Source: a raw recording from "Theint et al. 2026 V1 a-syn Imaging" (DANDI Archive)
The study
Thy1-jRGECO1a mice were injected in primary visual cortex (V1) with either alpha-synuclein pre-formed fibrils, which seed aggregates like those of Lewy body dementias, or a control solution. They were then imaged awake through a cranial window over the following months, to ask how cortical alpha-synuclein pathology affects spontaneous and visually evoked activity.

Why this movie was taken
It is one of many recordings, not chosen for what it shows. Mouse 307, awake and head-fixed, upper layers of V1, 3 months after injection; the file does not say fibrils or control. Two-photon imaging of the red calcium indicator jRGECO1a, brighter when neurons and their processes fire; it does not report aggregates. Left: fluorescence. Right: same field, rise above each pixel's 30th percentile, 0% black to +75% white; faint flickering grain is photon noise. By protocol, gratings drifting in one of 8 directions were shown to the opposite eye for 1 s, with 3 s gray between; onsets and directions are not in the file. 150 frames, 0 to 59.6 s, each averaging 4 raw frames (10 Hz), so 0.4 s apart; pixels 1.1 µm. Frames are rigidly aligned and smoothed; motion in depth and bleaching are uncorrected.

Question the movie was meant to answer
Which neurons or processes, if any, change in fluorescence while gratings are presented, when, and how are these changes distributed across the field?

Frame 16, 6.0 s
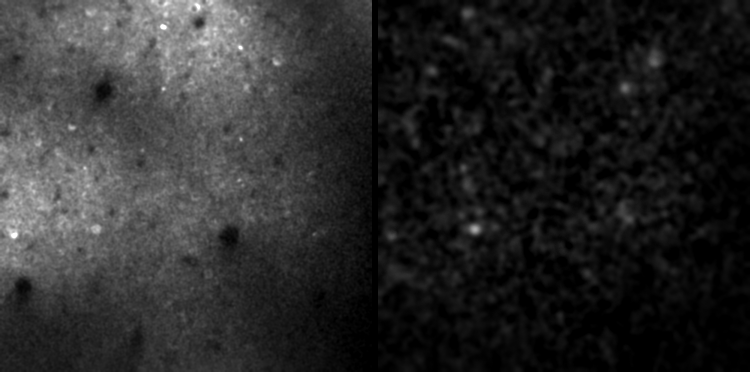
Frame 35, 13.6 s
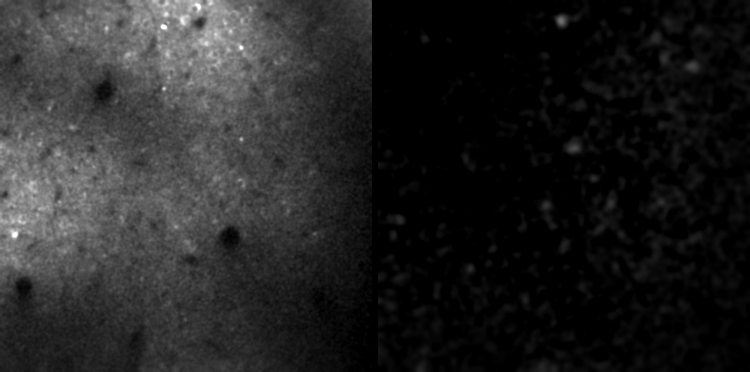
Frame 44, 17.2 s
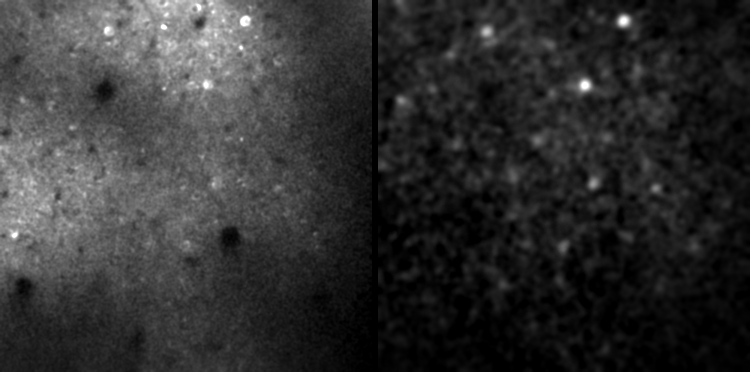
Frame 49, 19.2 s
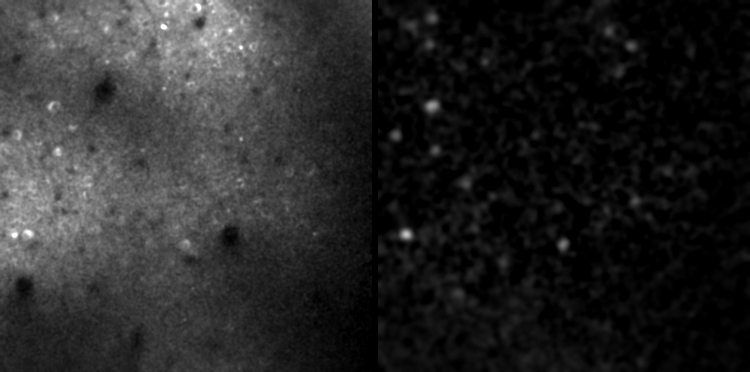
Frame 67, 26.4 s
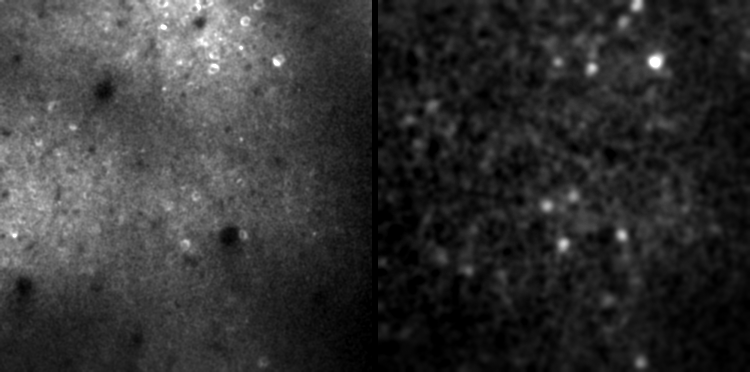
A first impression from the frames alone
Two recurring groups share one vessel-side neuron and appear in different cycles. The vessel-side soma lights with a middle neighbour and the distant edge cell at 18.4, 22.0 and 38.8 s. It lights instead with the adjacent central pair at 4.8 and 45.6 s, and weakly with that pair at 30.8 s. In the sheet frames the central pair is not clearly raised in the first set, nor the edge cell in the second. This refines the summary's view that there is no fixed ensemble: small motifs do return after many seconds. V1 neurons sharing direction preference are known to co-fire, so each motif may mark one direction or axis, with the vessel-side cell broadly tuned. Recurrent ensembles replayed without stimulus identity could look the same. With three repeats each, chance is not excluded.

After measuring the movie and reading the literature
Small neuron groups recur; shared cell is busy
Two small groups of visual-cortex neurons each light up together three times while a mouse watches moving gratings, but the neuron said to link them is active in 10 to 12 of 14-15 stimulus cycles, so its sharing cannot be told from the chance overlap of a busy cell.

Grating onsets and directions are not in the file, so the claim that each group marks a direction cannot be tested. What can be tested is whether the groups exist and whether one neuron truly joins them.

All six listed coincidences are in the fluorescence, two weakly: V with M and E2 at 18.4, 22.0 and 38.8 s, and V with P1 and P2 at 4.8, 30.8 and 45.6 s, the other set near baseline each time. Bleed is unlikely, because P1 and P2 also fire apart, and no whole-field dip falls then. Averaging could merge firing up to 0.4 s apart but not create it; the 60 s excerpt leaves only three repeats.

The full traces change the meaning. V fires 15 times before 47 s, then stops, and is active in 10-12 of 14-15 cycles. With each cell's rate and each moment's population activity kept, V meets M and E2 no more than expected (triple p=0.25), while V with P1 and P2 stays nominally above chance (p=0.022, uncorrected). Shifting V alone within its active period gives p=0.054-0.188 for both groups: chance is not excluded, nor is a real link. M and E2 also fire together near 50 s without V.

The separation of the groups mostly holds: the full pairs share no cycle for 7 of 10 cycle boundaries and one for 3 of 10, though single members of both sets share 5-8 cycles. E2 and P2 coincide less than chance (p=0.03, uncorrected).

Timing follows the stimulus schedule: 44 of 74 cells carry strong 4 s power against 3.7 expected, and 12 of 81 against 4.0 in the same field on a black screen. That residual excess, and one of four grating movies without locking, count against a pure stimulus account. V-P2 and V-W associations persist on the black screen, which fits shared input or arousal. Neither triple appears there, but none would be expected.

Cells with two disjoint recurrent partner sets are mostly expected by chance (16 against 12.9). The source paper could not be read; its record says nothing on groups. The nearest paper opened, PMC8376248, already describes neurons shared between V1 ensembles; nothing of substance is left as new. Treatment is unknown, so nothing bears on alpha-synuclein. Seen: coincidences, a busy cell, stimulus-period activity. Untested: shared tuning and cause.

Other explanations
1. Chance overlap of active cells with hand-picked frames. Enough for V+M+E2 (p=0.25), less so for V+P1+P2 (p=0.022, uncorrected); V-only shifts give p=0.054-0.188 for both. About 0.4 that it explains both motifs; it overlaps with the best explanation.

2. Recurrent intrinsic ensembles independent of the stimulus. For: V-W, V-P2 and E2-N stay associated on the black screen (residual r 0.36, 0.24, 0.50). Against: timing follows the stimulus period in most cells. The triples' absence there is uninformative. About 0.15.

3. Arousal or movement co-activation. Triple recurrence exceeds the rate-matched null in all six movies, black-screen ones included; ROIs as close as 6 px inflate this through bleed. No behaviour was available. About 0.15 as a contributor.

4. Depth motion, bleed, averaging or display. P1 and P2 fire separately and the other cells are far apart. The coincidences are in the left-panel fluorescence, so baseline display did not make them. Averaging 4 raw frames cannot create a response but would merge firing up to 0.4 s apart into 'together'. The excerpt (60 of 150 s) limits each motif to three repeats and could by itself make two groups look exclusive. Under 0.05 for motion or bleed.

5. An effect of alpha-synuclein: not testable, treatment unknown.

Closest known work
Nearest opened: PMC8376248 (Long-term stability of cortical ensembles; opened). Same: awake mouse V1 layer 2/3, two-photon, spontaneous and evoked coactivity tested against chance, and 'shared' neurons belonging to more than one stable ensemble (under 20%), about 50% in a single one. Differs: 5 min sessions over weeks, no alpha-synuclein model; here 60 s, one field, hand-picked triples. Left as new: nothing of substance, only one more possible example, not separated from chance.

PMC8643497 (Cortical circuit dysfunction in alpha-synucleinopathy; opened). Same: fibril-seeded mice and pairwise correlations compared with circular shuffles; whisking-associated correlations raised in seeded mice. Differs: S1, striatal seeding, no visual groups.

PMC3240386 (synchronization hubs in cat V1; not opened, result text only). Same idea: units synchronising with partners of differing orientation preference. Differs: spikes, gamma, anaesthetised cat.

PMC11015011 (onsemble/offsemble; not opened). Awake visual-cortex ensembles during stimuli; differs in analysing inactivated cells.

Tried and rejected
My own earlier reading that 'different cycles' fails was too strong: counted over all 10 cycle boundaries the full pairs share 0 or 1 cycle; only single members mix. A fixed 32 s direction order was sought as a lag-8 correlation of trial vectors: none found (-0.04 to -0.09). Trial-vector similarity within the motif cycles (4, 5, 9 and 1, 7, 11) was inconsistent (A 0.07 to 0.21; B -0.23 to 0.33; A-B mean -0.11 to -0.13), so directions could not be recovered. The pooled-onset test for 4 s periodicity missed the locking in this movie (p=0.14) though it found mouse 641; single-cell power found it. V's event phases alone are not significant (p=0.20). A first look-elsewhere count (34 V-containing sets against 5.6) used a shift null that ignores population synchrony; with synchrony kept it was 118 against 81, p=0.035 on a different binning, so V still has somewhat more recurrent partner sets than expected. Better-supported groups, chosen post hoc, are M+E2+N and P2+W (p=0.002 each).

